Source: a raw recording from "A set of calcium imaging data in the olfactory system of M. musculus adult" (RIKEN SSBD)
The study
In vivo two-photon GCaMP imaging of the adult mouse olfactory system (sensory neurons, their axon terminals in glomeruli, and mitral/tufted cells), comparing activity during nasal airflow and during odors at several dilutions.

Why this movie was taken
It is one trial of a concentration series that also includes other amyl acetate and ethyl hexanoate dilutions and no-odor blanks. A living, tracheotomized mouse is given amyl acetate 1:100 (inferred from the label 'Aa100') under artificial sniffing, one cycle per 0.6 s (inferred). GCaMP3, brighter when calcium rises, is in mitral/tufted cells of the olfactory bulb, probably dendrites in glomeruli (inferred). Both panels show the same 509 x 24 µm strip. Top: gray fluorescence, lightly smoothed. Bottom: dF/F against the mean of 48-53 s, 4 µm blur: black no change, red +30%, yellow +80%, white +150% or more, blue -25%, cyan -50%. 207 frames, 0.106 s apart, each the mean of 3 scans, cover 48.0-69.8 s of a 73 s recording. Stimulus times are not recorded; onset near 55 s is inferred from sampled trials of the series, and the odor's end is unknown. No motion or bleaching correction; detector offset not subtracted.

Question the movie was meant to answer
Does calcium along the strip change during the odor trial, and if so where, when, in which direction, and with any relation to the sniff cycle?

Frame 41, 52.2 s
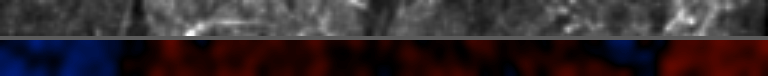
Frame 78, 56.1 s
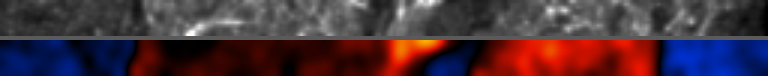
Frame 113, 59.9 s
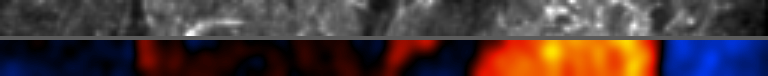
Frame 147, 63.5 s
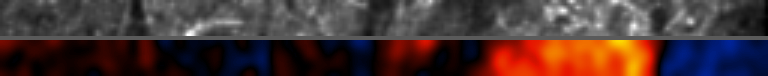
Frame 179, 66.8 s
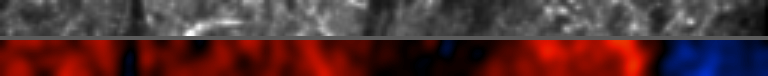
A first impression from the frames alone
A branched edge compartment of the recruited unit dips after onset, then steps up near 57.0 s and peaks 4-5 s after odor onset, while the core is strongest at once. Seen: at 55.4 s the core is the strongest spot. The kymograph, which samples near the edge, shows an abrupt rise near 55.2 s, a sag around 56.0-56.8 s, a step up near 57.0 s and its highest values around 59.3-60 s. From about 57.3 s the fluorescence panel shows a branched process at this edge that is barely visible at baseline. The edge stays among the strongest places until about 68 s. Inference: one receptor input shared by a glomerulus should not give two such different time courses. The unit may pool two glomeruli, or one dendrite or cell type (for example an external tufted cell) may be recruited late. A strong odor may also first saturate or inhibit one input and then let it recover. According to the notes, the amyl acetate 1:900 trial shows core and edge moving together, which would make the split dose dependent.

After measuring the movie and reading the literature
Edge of a responding unit joins late
In one strong-odor trial, a branched process at the edge of a responding olfactory unit, with weaker signal around it, stayed low for about 1.6 seconds and then rose within about one sniff to a long-lasting higher level, while the rest of the unit did not change.

Limits first. This is one process in one mouse, with one trial per dose. No repeat at 1:100 was available, and sensory input, inhibition and odor concentration were not recorded. The timing is measured; its cause is not.

A glomerulus gathers one receptor's sensory axons and passes the signal to several mitral and tufted cells. At odor onset, about 55.15 s, the unit on the right of the strip brightens and follows the 0.6 s sniff rhythm. For about 1.6 s a thin Y-shaped process at its edge moves with the rest. It then rises within about one sniff. Using a mask drawn from another trial, its dF/F goes from 0.79 to 1.29 while the core goes from 0.96 to 0.91; noise on such averages is about 0.035.

Motion, clipping and repeated frames do not explain it, and averaging three scans cannot make a step that lasts ten seconds. The first reader's late step and branched process hold. The early dip does not belong to the edge, since the core dips too, and the late peak is a plateau.

A further test narrowed my reading. After removing the process and a margin, the edge zone still rises in 8 of 8 columns, while 13 of 13 columns across the rest of the unit stay within about 12%. The rise is strongest on the process and falls with distance. A single neurite with spread light or finer branches fits, but so does a second small unit with its own late input. I now put these close together, about 45% and 40%.

At nine-fold weaker odor the process responds from the first sniff (residual correlation 0.69-0.75), although its strength relative to the core is lower than after the step at 1:100. Ethyl hexanoate 1:300 drives unit and process slowly together, with the process weak. The blank and 1:2700 do not drive the process, but the blank is displaced and a weak control. Late local rises also occur near x 400-430 in 4 of 4 odor trials, one of them larger than this step, so lateness as such is not special here.

Sister output cells with different timing are known, and higher concentration can weaken or reverse excitation seen at lower concentration (PMC5890244); sister tufted cells differ in latency (PMC6597857). What remains is a one-sniff rise several sniffs into a strong odor, beside a steady core. The source paper could not be found. Repeated, interleaved dilutions with the process traced to its soma and sensory terminals imaged would decide.

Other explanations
1) A second unit or glomerular compartment at the edge, with its own input that is recruited or recovers late (about 40%). For: the zone x 594-656 rises in 8 of 8 columns without the process, 0 of 13 columns outside rise by more than 9%; in Ehx 1:300 the process/core ratio is low throughout (0.52-0.71), like Aa 1:100 before the step (0.74-0.89), so edge and core may be tuned differently. Against: rise is steepest on the process; out-of-focus spread was not measured.

2) Trial variability, order or odor history as the reason 1:100 and 1:900 differ (about 50%; compatible with either explanation above). One trial each.

3) Focus or lateral motion at 57 s (<3%). Shift before/after 0.12/0.25 px in x; end-segment correlation 0.987-0.992 across the step.

4) A step in delivered odor (<3% for one shared by the unit): core shows none. No odor trace exists.

5) Display, clipping, spliced frames or averaging (<2%). No duplicate frames, clipped pixels 0.07% in the process and 0.03% in the core. Averaging 3 scans sets 0.1 s resolution and cannot create a step lasting 10 s. The light smoothing can widen the process, so it may contribute to the zone. The 48-69.8 s excerpt hides the end of the response. The detector offset can change ratios but not the timing.

6) Slow GCaMP3 build-up (<3%): the process rises in about 0.3 s at 1:900.

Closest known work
PMC5890244 (opened passages), nearest: sister M/T cells of the M72 glomerulus respond with diverse timing, and for a weak ligand higher concentration could attenuate or reverse an excitation seen at lower concentration. Same: elements thought to share a unit diverge, and the stronger dose holds one back. Differs: spikes averaged by sniff in awake mice, known glomerulus.

PMC6597857 (opened passages): sister superficial tufted cells of one glomerulus differ in onset latency and time to peak. Same: divergence within a glomerulus under artificial inhalation. Differs: tens to hundreds of milliseconds within one inhalation.

PMC8059884 (opened passages): glutamate onto tufts can facilitate, adapt or be suppressed over sniffs, dependent on concentration, matching M/T calcium. Same: multi-sniff, dose-dependent change. Differs: whole glomeruli; it would favour the second-unit rival.

PMC12236928 (opened passages): M/T cells are suppressed by earlier-activated glomeruli at higher concentration. Possible mechanism, over roughly 200 ms.

PMC4672005 (opened passages): M/T temporal profiles change with concentration and over sniffs.

PMC3578271 (opened passages): ON, OFF and inhibited juxtaglomerular cells.

LEFT AS NEW: a late, one-sniff rise about 1.6 s into a strong odor in a branched process and its edge zone, while the adjoining core is steady, in one trial.

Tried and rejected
Edge-specific early dip: rejected, the core dips too. "Only the neurite changes": tested and narrowed, the edge zone rises too. "Same high state at 1:900": weakened by the lower process/core ratio. Uniqueness: weakened, late local steps occur elsewhere and in Ehx 1:300 a larger one. Circular mask: repeated with an independent mask, step remains. Motion, clipping, duplicates, odor step: not supported. One outlier registration at 60 s in Ehx 1:300 was ignored. The blank's negative template values are not read as biology because it is displaced. First registration failed on an unsupported argument, redone in a check. Repeat trial not in the list.

